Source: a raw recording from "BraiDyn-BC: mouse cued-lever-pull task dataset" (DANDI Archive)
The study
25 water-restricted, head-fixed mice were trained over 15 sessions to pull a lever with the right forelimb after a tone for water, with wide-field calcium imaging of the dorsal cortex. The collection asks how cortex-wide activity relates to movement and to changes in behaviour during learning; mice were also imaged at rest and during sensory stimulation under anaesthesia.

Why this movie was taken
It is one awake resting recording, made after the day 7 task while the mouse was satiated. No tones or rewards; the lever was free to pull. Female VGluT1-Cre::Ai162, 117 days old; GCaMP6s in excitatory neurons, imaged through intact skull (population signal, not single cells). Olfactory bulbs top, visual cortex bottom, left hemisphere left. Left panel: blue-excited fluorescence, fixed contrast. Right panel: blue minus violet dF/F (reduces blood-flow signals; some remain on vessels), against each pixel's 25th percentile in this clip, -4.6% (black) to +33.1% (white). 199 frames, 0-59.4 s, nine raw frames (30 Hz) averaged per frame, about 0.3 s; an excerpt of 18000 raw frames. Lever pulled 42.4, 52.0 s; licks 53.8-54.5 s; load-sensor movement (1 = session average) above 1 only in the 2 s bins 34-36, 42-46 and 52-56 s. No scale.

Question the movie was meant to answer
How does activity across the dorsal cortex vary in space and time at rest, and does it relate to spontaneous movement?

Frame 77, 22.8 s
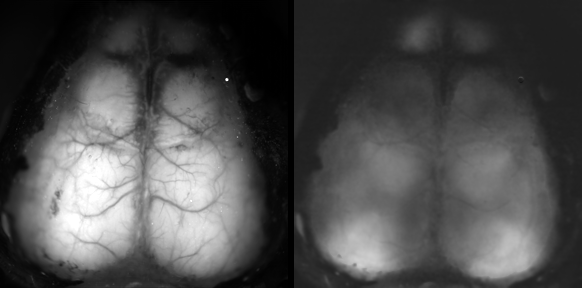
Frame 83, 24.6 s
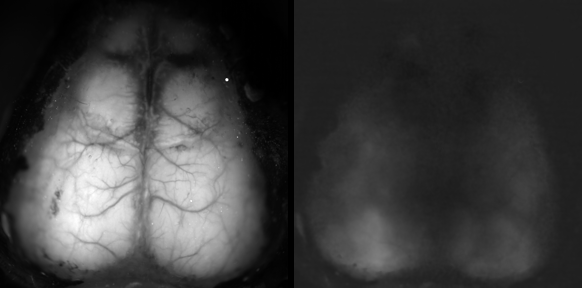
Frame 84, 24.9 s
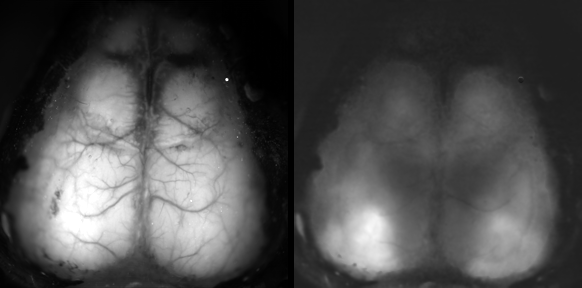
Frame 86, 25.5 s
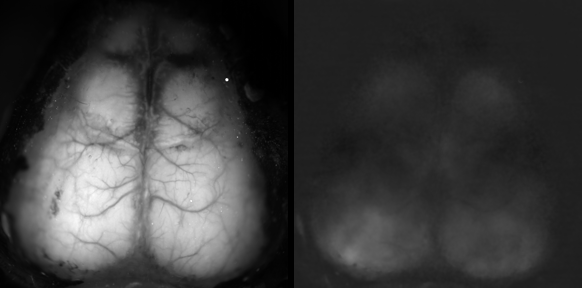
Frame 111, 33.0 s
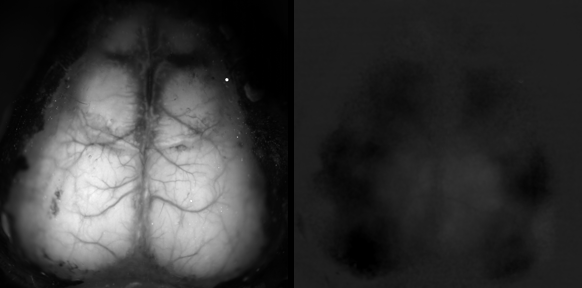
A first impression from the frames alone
A quiet state with a dark lateral rim and spared medial cortex precedes posterior bursts by about 2-3 s, including the one at the first pull. Seen: at 20.1, 33.0 and 39.0-40.5 s lateral somatosensory and much of frontal and visual cortex lie at or below reference, while medial somatosensory-parietal cortex stays slightly raised. The posterior pattern with bulbs follows at 22.8, 35.1 and 42.0-42.6 s, the last around the 42.4 s pull. Faint medial patches also preceded the 52.0 s pull. Inference: this may be a preparatory or low-input state in which limb-trunk cortex activates first, so cortex might predict a movement or arousal event seconds ahead. Caveats: there are only three cases, another burst intervenes at 33.3 s, and medial patches also occur without a pull, as near 26.7 and 30.6 s.

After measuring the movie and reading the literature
Spared limb cortex in quiet moments predicts little
In brief quiet moments of one resting mouse's cortex, the edges, front and visual areas dim while the limb area stays near its usual level, but bursts at the back of the brain followed 3 of 5 such moments in this mouse and 1 of 7 in two others, which is no more than this small test expects by chance.

The forecast fails first: posterior bursts followed this quiet pattern in 3 of 5 runs in this movie, where shifting the bursts in time gives 1.27 (p about 0.12), and in 1 of 7 runs in two other resting mice, where it gives 1.77. The full 10 min recordings and fast movement data, which a firm test needs, were not available.

The picture itself is real. Between frequent bilateral events this mouse's dorsal cortex passes through brief low states, and in 3 of 3 named epochs lateral somatosensory, frontal and visual cortex were low while the medial limb-trunk area was not. Lateral cortex lay 1.4-2.8% below reference and medial cortex 0.2-1.8% above, against background noise of 0.14%. The maps resemble each other (r 0.51-0.67), and blue light alone shows the contrast, although violet subtraction supplies about half of it at 40.2-40.5 s. Ranking each region against itself, which removes the display reference, leaves it: lateral mostly at 0.04-0.12, medial at 0.30-0.45 in most frames. So medial cortex is spared, not switched on, and 'limb cortex activates first' is not what is seen.

The sequence holds cleanly in 1 of 3. Frontal and then visual events separate the first state from its burst, and a medial-frontal burst at 33.3 s separates the second; only the state before the first pull has no large intervening event.

Moving the regions by 6 px or using ranks did not bring the lead to p<0.05. The contrast tracks the posterior signal at zero lag (r 0.70, partly shared regions) and barely at 2.7 s (0.13). Against my reading, the template did better here than other quiet runs (3 of 5 against 2-3 of 9, Fisher p 0.20), p fell to 0.07 at the strictest settings, and template frames preceded 3 of 6 resting pulls (p 0.039 at two of four thresholds). But two of those pulls are discovery cases, the other resting mice gave 1 of 4, and the claimed 1.5-3.6 s window gave 1 of 6.

Averaging nine frames cannot make a 2-3 s gap, but picking three cases from one minute of ten can make chance look like order. I infer one of several low configurations between frequent events; its cause is untested and a modest effect in this mouse remains possible. The source paper does not analyse it in the passages read. The nearest opened paper, PMC9671502, already reports motor-cortex inhibition from about 5 s before self-initiated lever pulls; only this particular spared-medial map would be left as new.

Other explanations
1. Preparatory or low-input state with limb-trunk cortex leading, forecasting a pull or arousal burst (about 8%).
For: template frames lay within 3.6 s before 3 of 6 pulls in the three resting movies (circular-shift mean 1.2-1.3, p 0.039 at two of four thresholds); 2 of those 3 are in the discovery movie.
Against: p 0.13-0.26 at the other two thresholds; 1 of 6 in the 1.5-3.6 s window (p 0.59-0.74); 1 of 4 in the other resting mice (p 0.60-0.92); 0-3 of 10 in the same mouse's day-15 task movie (p 0.37-1.0). Uncorrected for many settings.

2. Any quiet moment precedes bursts, a general pause-then-burst rhythm (about 10%).
For: 5 of 5 main-movie bursts had a quiet frame within 3.6 s before; global autocorrelation is -0.05 to -0.15 at 2.7-3.6 s.
Against: quiet-only runs were followed by bursts at about chance (2 of 9, 0.22 against 0.25).

3. Blood flow, bleaching, motion, averaging or display (under 5% for the pattern).
For: violet contrast anticorrelates with the corrected one (-0.82); subtraction supplies about half at 40.2-40.5 s; the 25th-percentile reference makes a quarter of each pixel's frames dark by construction.
Against: the contrast is in blue alone at all three epochs, bilateral, and survives ranking each region against itself. There is no projection; averaging nine frames (0.3 s) blurs fast order but cannot make a 2-3 s gap. Choosing one minute of ten and three cases from it could well make a chance sequence look regular.

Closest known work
Nearest: PMC9671502 (Mitelut et al. 2022, eLife; opened in passages). Same: wide-field calcium imaging, self-initiated lever pulls in mice, cortical change seconds ahead, including inhibition of motor cortex from about 5 s before pulls and fewer body movements before a pull. Differs: water-deprived mice pulling for reward, many sessions, decoding against random segments. Left as new: only the specific map (dark lateral rim, spared medial somatosensory cortex) in satiated rest, which I did not find in the passages read; its link to bursts is not established here.

PMC12871110 (Shank3b preprint; opened in passages). Same: resting wide-field imaging, recurring motifs, cortical activity in the second before spontaneous forepaw movement. Differs: genotype question; not this map.

PMC5328594 (single-neuron spiking and mesoscopic maps, eLife 2017; opened in passages). Same: diverse spontaneous cortical motifs in awake mice, mostly quiet wakefulness. Differs: spike-triggered maps, no burst prediction.

PMC12307678 (source paper; opened in passages): bulb and visual signals follow the pupil in the task.

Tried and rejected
- Artefact account: tested with blue and reconstructed violet signals and with rank-based regions; rejected as the source of the pattern.
- Prediction of bursts: circular-shift tests over four contrast thresholds, two burst thresholds and two windows in three groups of movies; none reached p<0.05, lowest 0.07 in the main movie. Repeated with regions moved 6 px and with a rank-based template: none reached 0.05.
- Prediction of pulls: p 0.039 only in the pooled resting data that include the discovery cases, at two of four thresholds and only in the 0-3.6 s window; rejected as uncorrected and not repeated.
- Burst-aligned averages of the contrast in three resting movies: no raised mean 2-3 s before onset, although the three discovery cases individually show it.
- Medial patches before the 52.0 s pull: averaged over 50.7-51.3 s, medial (+0.2/0.0) does not exceed lateral (+0.5/0.0); one frame at 51.3 s qualifies.
- Regions in the other mice were set by eye from landmarks and SD maps, not atlas-registered.

